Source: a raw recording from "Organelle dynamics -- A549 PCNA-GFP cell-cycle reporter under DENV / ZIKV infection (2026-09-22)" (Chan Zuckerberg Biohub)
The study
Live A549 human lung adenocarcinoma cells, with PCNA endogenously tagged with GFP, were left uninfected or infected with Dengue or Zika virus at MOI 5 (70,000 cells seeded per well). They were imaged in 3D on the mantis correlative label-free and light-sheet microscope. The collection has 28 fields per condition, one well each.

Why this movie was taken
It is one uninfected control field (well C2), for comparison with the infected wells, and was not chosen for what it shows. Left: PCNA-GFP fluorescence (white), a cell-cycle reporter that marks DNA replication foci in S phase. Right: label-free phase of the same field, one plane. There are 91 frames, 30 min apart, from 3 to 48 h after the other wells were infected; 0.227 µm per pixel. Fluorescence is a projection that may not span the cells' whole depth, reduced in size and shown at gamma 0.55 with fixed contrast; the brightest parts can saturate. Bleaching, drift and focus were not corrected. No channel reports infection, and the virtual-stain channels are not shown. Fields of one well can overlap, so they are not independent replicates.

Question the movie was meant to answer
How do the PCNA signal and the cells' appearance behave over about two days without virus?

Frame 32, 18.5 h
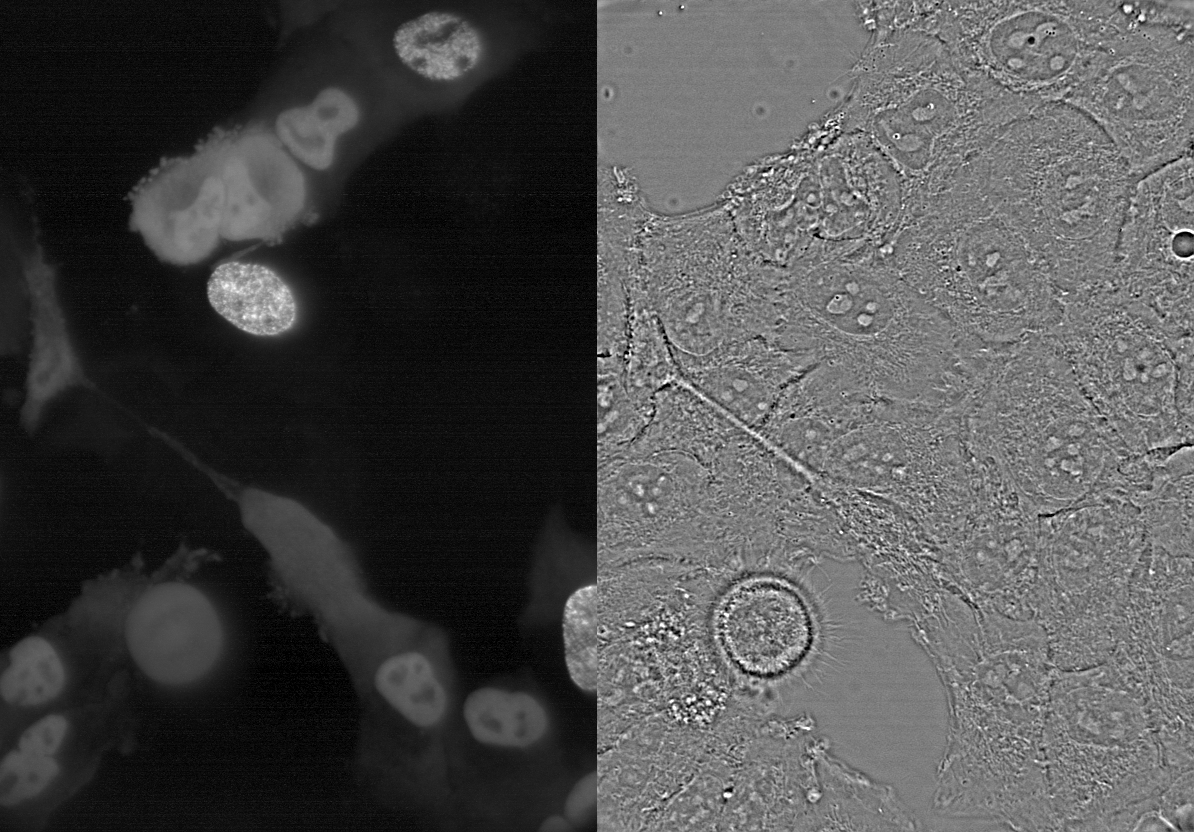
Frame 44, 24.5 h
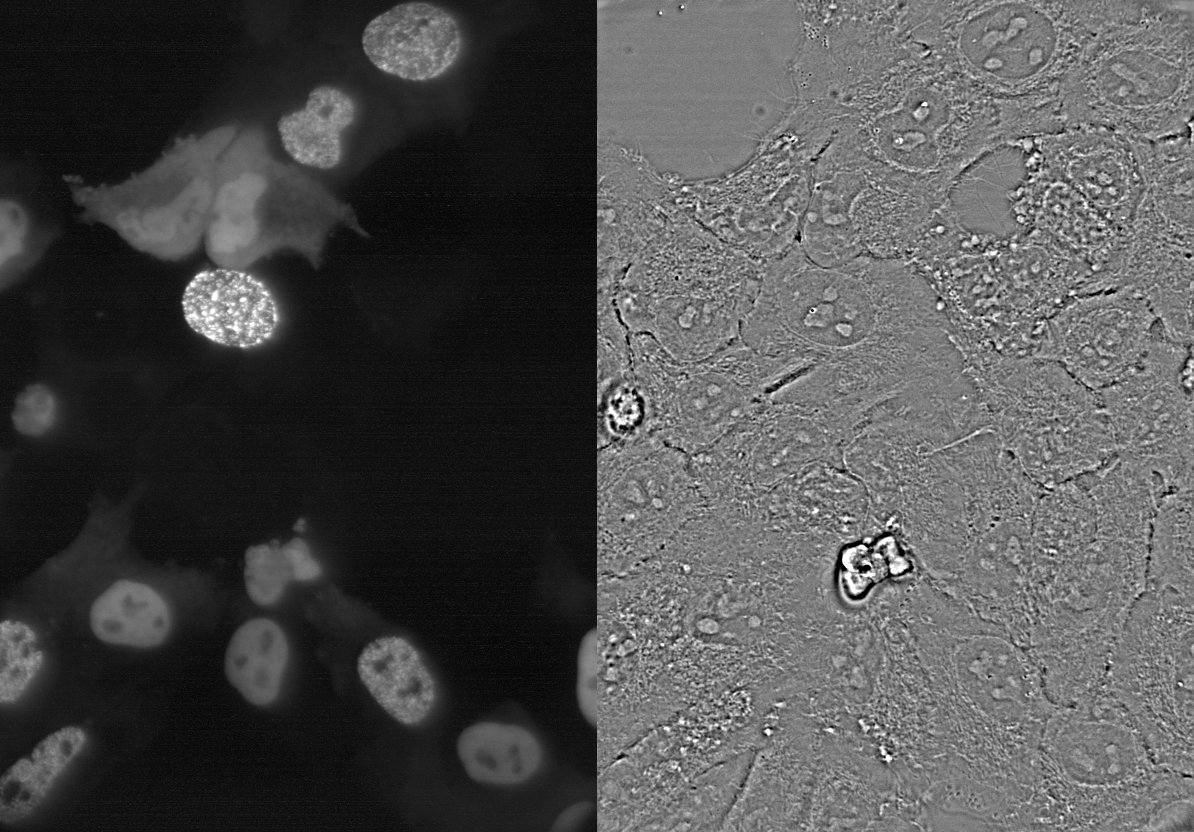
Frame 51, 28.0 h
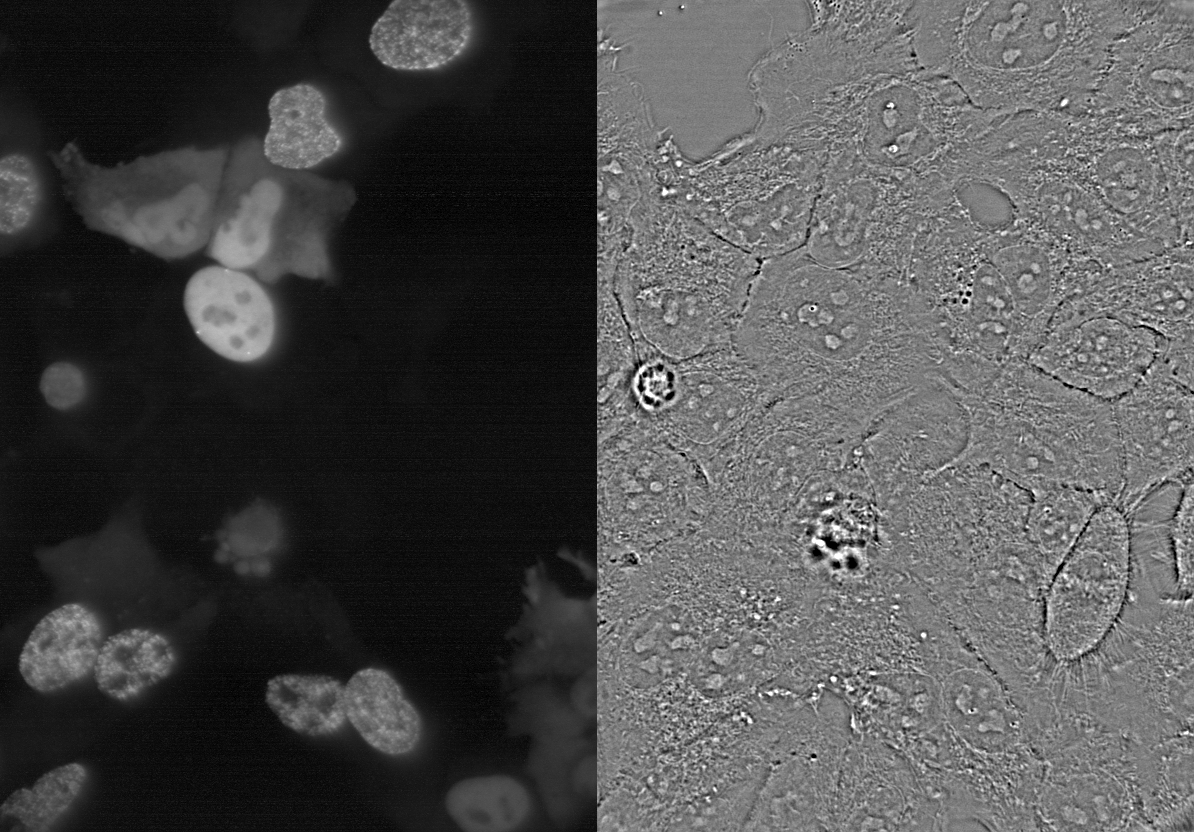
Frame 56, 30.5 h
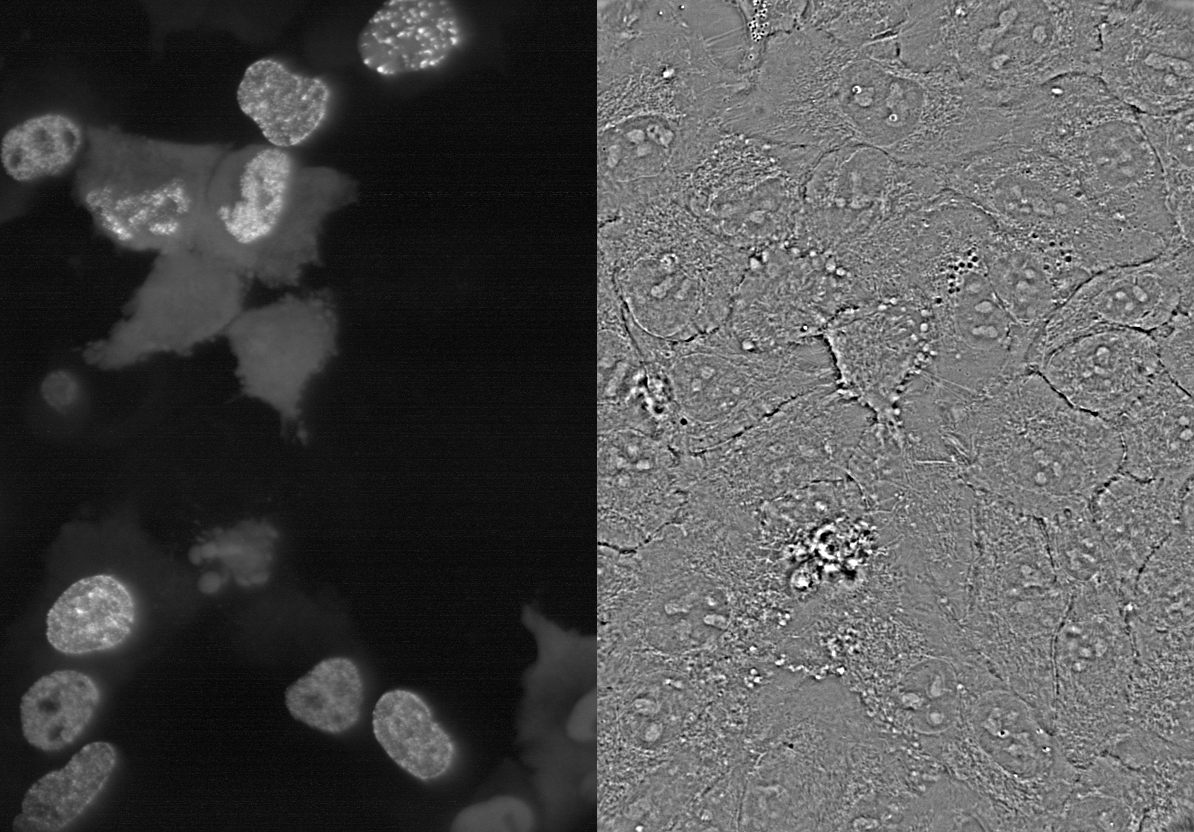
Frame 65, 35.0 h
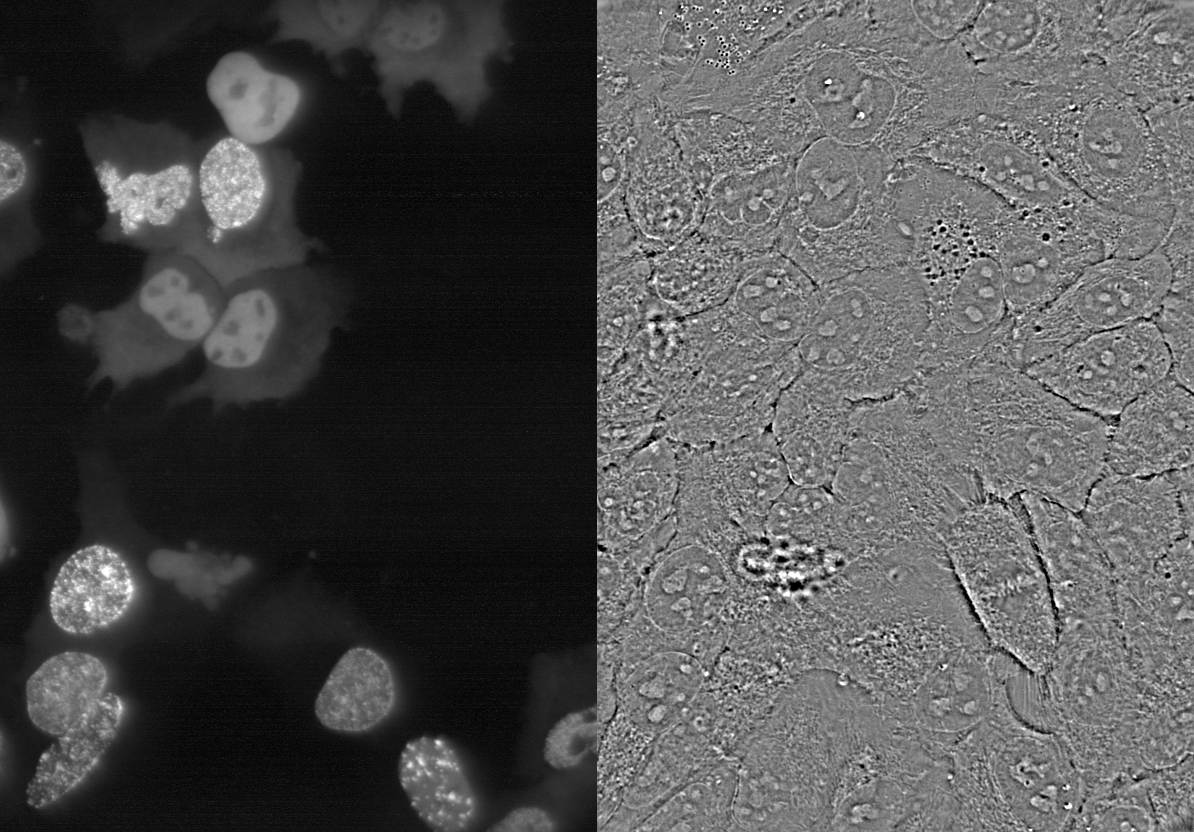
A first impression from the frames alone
Cytoplasmic PCNA retention that recurs over two generations of one lineage. Frames: after division at 16.5 h both daughters hold much PCNA in the cytoplasm for about 12 h. After their own divisions (45.5-46.5 h), granddaughter nuclei, where visible, are about as bright as the cytoplasm at 48 h, while other daughters of that age show clear nuclear contrast. The mother and both daughters were among the brightest tagged cells. Inference: PCNA excess over import or binding capacity, an import defect, or faulty envelope assembly. Recurrence in both branches favours a cell-intrinsic, inherited cause over chance damage.

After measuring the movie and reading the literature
Some newborn nuclei are slow to regain PCNA
In 3 of 19 hand-picked divisions of uninfected cells, both sisters kept much of a DNA-replication protein outside the nucleus in the first hours after dividing, for 10 hours or more in most of them; one pair was followed to full recovery, and why it happens was not tested.

First, what could not be tested: no envelope, import or DNA marker was filmed, so the cause is open; granddaughters are seen for only 1.5-2.5 h; disc placement was neither blinded nor repeated.

When a human cell divides, its nuclear envelope breaks down and PCNA, normally nuclear, floods the cell. Most daughters here regain clear nuclear contrast within about two hours. In this uninfected A549 field one mother, cleaved by 16.5 h, made two daughters that did not. Their nuclear/cytoplasmic ratio was 1.2 and 1.8 at 2.5 h and about 1.9 at 6 h, against a median near 4.4 (2.1-8.0) for 24 accepted readings of other daughters. Cytoplasmic signal persisted until foci appeared at 12.5-14 h. Late-G1 readings vary about twofold with disc position.

The same both-sister pattern occurs in 3 of 19 hand-picked divisions across five control movies: this one, 0095 (still low at 19.5 h) and 0076 (one sister near 2.9 by 6 h, both near 3 by 17.5 h). These are fields of one well. The split is not clean: a 0003 cell reads 1.14 at 2.5 h, a doubtful reading in this field is 1.66, and some normal pairs are near 2 at 1.5 h.

The first reader's causes survive only in part. Total PCNA does not explain all cases: the mother's 1389 resembles a neighbour's 1274 with normal daughters, and a 2662 cell also had normal daughters. However, this mother was the brightest at metaphase (219 against 87-150), while the 0095 case was dim (108), so excess stays possible for this lineage. A stable import defect is unlikely, since the daughters reached ratios of 8-13 in S and 8-11 in G2. Three measured granddaughters read 0.7-1.1, but too early to call recurrence established.

The best reading, untested, is a newborn nucleus with a leaky barrier or slow import. Another cell in 0076 shows that PCNA can report such a failure: a wrinkled nucleus empties between two frames and refills within hours, its sister unaffected. Lobed nuclei with normal ratios show that shape is not sufficient.

Could processing produce it? Partial-depth projection and thickness may lower ratios in rounded granddaughters. In spread daughters thin cytoplasm should raise the ratio, but a projection missing part of the nucleus cannot be excluded without the stacks. Gamma was inverted, but the black point was only estimated.

The record has no paper. The nearest opened work is CHMP7 depletion in HeLa, which weakens GFP-NLS retention at 90 min. Left as new is a long, both-sister form in untreated cells, in three divisions. Cytoplasmic PCNA after division in infected wells should be counted against controls.

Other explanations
PCNA EXCESS over import or binding capacity (about 12%). For: the case mother has the highest metaphase brightness of the first generation (219) and its daughters are brighter still; cytoplasm clears as foci load. Against: totals overlap normals (1389 against 1274 and 2662 with normal daughters); the 0095 case is dim (108); G2 nuclei without foci hold N/C 8-11. Metaphase rounding thickens small cells, so brightness is not concentration.

TRAIT INHERITED by this lineage (about 10%). For: 2 of 2 daughters and 3 of 3 measured granddaughters low. Against: recovery in S and G2; the pattern in 2 other fields; granddaughters followed 1.5-2.5 h, an age when some normal cells read about 2 or lower.

REPEATED INTERPHASE RUPTURE (about 15%, inside the best class). For: one such event in 0076; the right case daughter reads 3.3 then 1.7. Against: no sudden emptying of the case nuclei in the frames viewed; 30 min sampling could miss it.

SLOW END OF NORMAL VARIATION (about 15%). For: the continuum. Against: 0095 is still low at 19.5 h.

LIGHT OR CULTURE STRESS as upstream cause (about 20%, overlapping). No unlit control; untestable here.

PROJECTION OR THICKNESS as whole cause (about 5% for daughters, more for rounded granddaughters).

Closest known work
Nearest: PMC5069351 (passages opened): CHMP7 loss in HeLa impairs post-mitotic compartmentalisation of GFP-NLS. Same: weak nuclear retention after mitosis. Differs: siRNA, measured to about 90 min. Left as new: an untreated, long-lasting, both-sister case seen with PCNA, in 3 divisions.

PMC13761373 (passages opened): NLS-GFP in MEFs; blebs within 12 h of mitosis lead to ruptures. Differs: bleb ruptures, not loss from telophase in both sisters.

PMC11429855 (passages opened): RanGAP1 or Nup93 degradation blocks import from telophase; control cargo is mostly nuclear by 5 h. Differs: engineered; those nuclei are small and lack nucleoli, while nucleoli are visible here.

PMC11379398 (passages opened): Ankle2 loss in Drosophila, defective nuclear reassembly.

PMC11123513 (review, passages opened): mitotic reassembly and rupture repair.

PMC5464964 (passages opened): endogenous mRuby-PCNA reporter; PCNA redistributes at envelope breakdown. Passages read report no daughters with persistent cytoplasmic PCNA.

PMC5069676 (abstract only): PCNA export in leukaemia cells.

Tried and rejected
NOT RUN. Blinded or repeated disc placement, full-lineage tracking, and a check of field overlap were not done before the call budget ran out. NOT POSSIBLE HERE. NLS, lamin or DNA reporter; following granddaughters past 48 h; unlit control; raw z-stacks.

REJECTED READINGS. Discs that missed: L2 (1.08, redone 6.14), D1 at f83 (4.36, redone with cytoplasm too dim, 15.6, not used), E2 at f39 (1.82, cytoplasm disc at the nuclear edge; redo 32.8 lay on background), C2 at f28, Q2 (1.42, redone 3.56), R2 (1.82, redone 2.07), G1 (1.03, redone 1.19), H2 at f68 (2.52, redone 2.86). In a check, A1, E2, H2, J1, M2a and N1 at f80 had cytoplasm discs on background or cell edge. Redoing was unblinded and mostly raised control values, so it could exaggerate the contrast.

Automatic metaphase outlines leaked into neighbours and were replaced by circles. Lobing alone was rejected as sufficient.

